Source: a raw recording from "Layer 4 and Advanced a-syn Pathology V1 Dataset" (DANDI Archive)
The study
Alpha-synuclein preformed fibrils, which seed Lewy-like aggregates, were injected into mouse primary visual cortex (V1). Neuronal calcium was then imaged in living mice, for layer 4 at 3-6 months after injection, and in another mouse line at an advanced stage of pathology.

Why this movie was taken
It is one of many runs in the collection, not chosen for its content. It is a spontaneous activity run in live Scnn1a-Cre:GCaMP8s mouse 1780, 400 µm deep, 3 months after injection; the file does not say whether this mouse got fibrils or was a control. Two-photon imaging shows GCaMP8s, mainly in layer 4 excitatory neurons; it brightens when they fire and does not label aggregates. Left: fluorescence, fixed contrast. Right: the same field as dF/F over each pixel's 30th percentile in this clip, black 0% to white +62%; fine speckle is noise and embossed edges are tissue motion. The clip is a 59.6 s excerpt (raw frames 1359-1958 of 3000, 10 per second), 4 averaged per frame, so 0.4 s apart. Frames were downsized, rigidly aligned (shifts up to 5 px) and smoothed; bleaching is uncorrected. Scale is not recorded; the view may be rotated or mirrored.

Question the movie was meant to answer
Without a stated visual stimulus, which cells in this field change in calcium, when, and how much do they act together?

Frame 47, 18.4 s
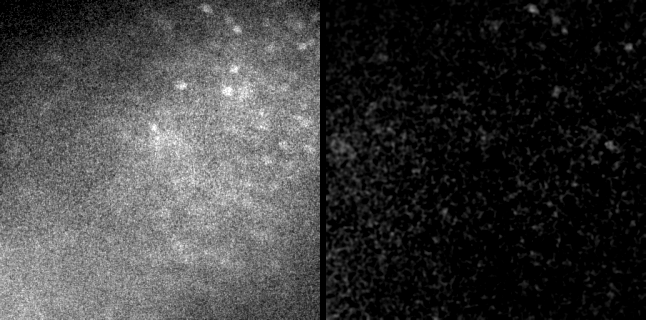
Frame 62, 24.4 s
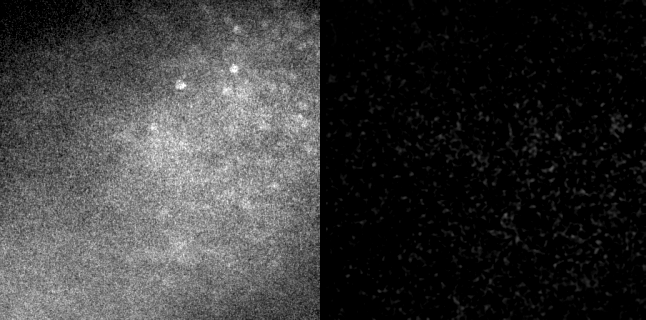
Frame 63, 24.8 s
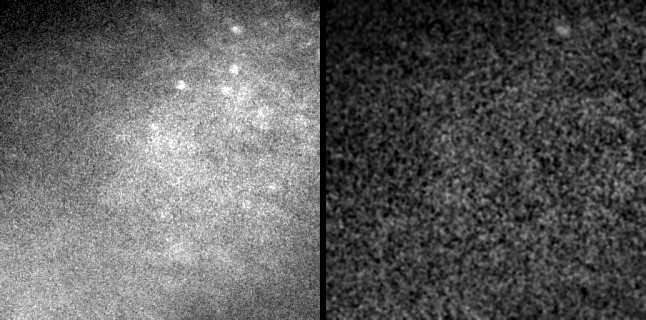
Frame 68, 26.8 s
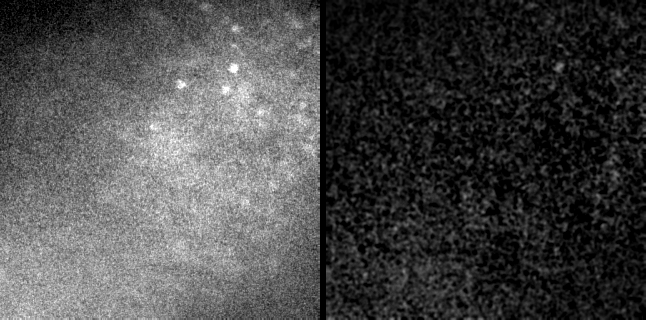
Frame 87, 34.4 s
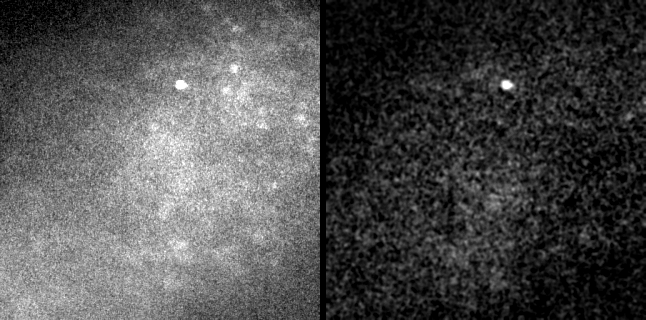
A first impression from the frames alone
The constellation of active cells at 18.4 s seems to return at 50.8 s. Seen: at 18.4 s a cell at the very edge, the recurrently active cell beside it, another cell near the adjoining edge and a lone faint spot in sparse tissue all stand out in dF/F. At 50.8 s spots appear at what look like the same places, including the lone distant spot. The notes treat these as two unrelated moments. The steadily bright neuron is dimmer in raw fluorescence at 18.4 s and again by 51.2 s. Inference: either a loose layer 4 ensemble is reactivated about 32 s later, or the brain revisits the same alternative imaging plane. The dimming favours the plane, but the strong, staggered transients around 50.8 s leave room for real co-firing. The match was made by eye on faint spots.

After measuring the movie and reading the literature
Same few spots brighten twice, cause unresolved
In one recording of a mouse's visual cortex, four spots brightened together at about 18 and 51 seconds, both times while the picture was shifted sideways, but three other shifts did not bring them back, so a change of imaging depth, movement-related firing and coincidence cannot be separated.

What failed comes first. Corrected for searching all frame pairs, the recurrence is not significant (p = 0.21). Only 2 of 5 displaced runs show it. Depth, behaviour and the full recording could not be examined.

What is seen: four spots, two clear and two faint, are bright at matching places in both moments, 18.4 s and about 50.8 s, in one of six movies. They include three of the reader's four named cells, among them the lone distant spot. The recurrently active neuron is not part of the first set; a neighbour about 13 px away is. With frame 47 as template, the best distant matches in the clip are frames 127-133. Blind detection also ranks 46 and 127 as the most alike distant pair, sharing five of eight spots. Two cells carry most of the match, and the near-zero probability for the four chosen spots is post hoc.

Both moments fall on displaced frames. Edge strips left by the alignment show a horizontal shift of 2-3 px through most of the second and 0.55-0.76 px, in the same direction, in the first. Sideways tissue motion can accompany motion in depth (inference; depth shifts in V1 are documented). In the second episode three of five steady cells dim, as a focus change would give.

The same measurements also speak against that account. No steady cell dims unusually in the first episode, and one is at its brightest. Three other displaced runs, one reaching 5 px, bring back at most one spot. Two of the spots brighten just before the lateral jump, although 0.4 s averaging makes this timing coarse. The surrounding tissue does not clearly match, and the closest paper says somata change little with a few microns. Before frame 119 the link with displacement is weak (r 0.17-0.21, p 0.11 and 0.056).

Averaging and projection are unlikely causes: averaging four frames dims spots, and the traces come from the raw-intensity panel rather than dF/F. Excerpting matters more: a 600-frame clip out of 3,000 gives two events and no chance to see whether the set recurs.

I therefore rank a motion-linked focus change first (about 45%), movement-linked firing next (30%), then motion-independent reactivation and chance overlap (10% each). The cause is untested. Recurring ensembles are known in layer 2/3; no source paper was found. Treatment of this mouse is unknown, so nothing here bears on synuclein or on layer 4 in general.

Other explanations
(a) Movement- or arousal-linked firing of overlapping cells, about 30%. For: A and B exceed z 12 at 132-133; A and B rise before the lateral jump and B rises again during an established shift; tissue background does not match. Against: 3 of 5 displaced runs lack the set; PMC5030095 reports excitatory V1 cells largely unresponsive to locomotion in darkness, with similar layer 4 results. Behaviour and lighting here are unrecorded, so untested.
(b) Ensemble reactivation independent of motion, about 10%. For: the most alike distant pair in a blind search; most displaced runs do not show the set. Against: p 0.21, two events only, both in displaced frames, A and B carry most of the match, and they also brighten separately (A 26.4 and 38.8 s, B 41.6 s).
(c) Chance overlap of independently active cells, about 10%. For: p 0.21 corrected for the search. Against: the template ranking and L appearing on consecutive frames in both episodes.
(d) Registration, edge, averaging or display, about 5%. Residual misalignment is at most 0.53 px; L, B and M are away from A's top edge. My traces use the left panel, so the dF/F baseline did not create them. Averaging four raw frames would blur and dim spots, not brighten them; S1 and S2 sharpness is not reduced in episode 1 (2.12 vs 1.92, 3.07 vs 2.51) and mixed in episode 2 (1.76, 2.69). Averaging does limit timing to 0.4 s, so A's one-frame lead is weak.
(e) Spliced or repeated frames: distant frame correlations are only about 0.1.

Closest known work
Nearest: PMC7318612 (passages read): V1 imaging with running; axial shifts of several microns change ROI intensity and mimic activity, corrected with a reference volume. Same: motion-linked brightness. Differs: synaptic boutons, depth measured; it says ~10 um somata change relatively little with a few microns, which counts against the focus account here.
PMC8376248 (passages read): ensembles in layer 2/3 of visual cortex recur in spontaneous activity and over weeks. Same: reappearing cell groups. Differs: layer, many events, comparison with shuffled data.
PMC5030095 (passages read): locomotion effects on layer 2/3 and 4 V1 cells depend on visual context. Differs: no recurring set examined.
PMC8643497 (passages read): striatal fibrils raise activity and whisking-linked correlation in S1 layer 2/3. Differs: region, layer, seeding site; treatment of this mouse unknown.
Left as new: only one example of four spots co-brightening twice, with cause untested; no new principle.

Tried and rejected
Tests the claim needs and their outcome. Template and blind recurrence: template passes post hoc, search-corrected fails (p 0.21). Does every displacement bring the set back: no, 2 of 5 runs. Does lateral offset alone predict it: no, similar offsets without the spots. Do steady cells dim: 3 of 5 in episode 2, 0 of 5 in episode 1. Background as depth readout: no clear match, and control templates gave comparable or larger distant correlations. Mirror order: not specific. S1 dimming as marker: rejected. Could not be run: correlation with all 3,000 raw frames, a z-stack, a behaviour trace, another clip of this plane.
The first registration call failed on an unsupported argument and was replaced by my own cross-correlation.

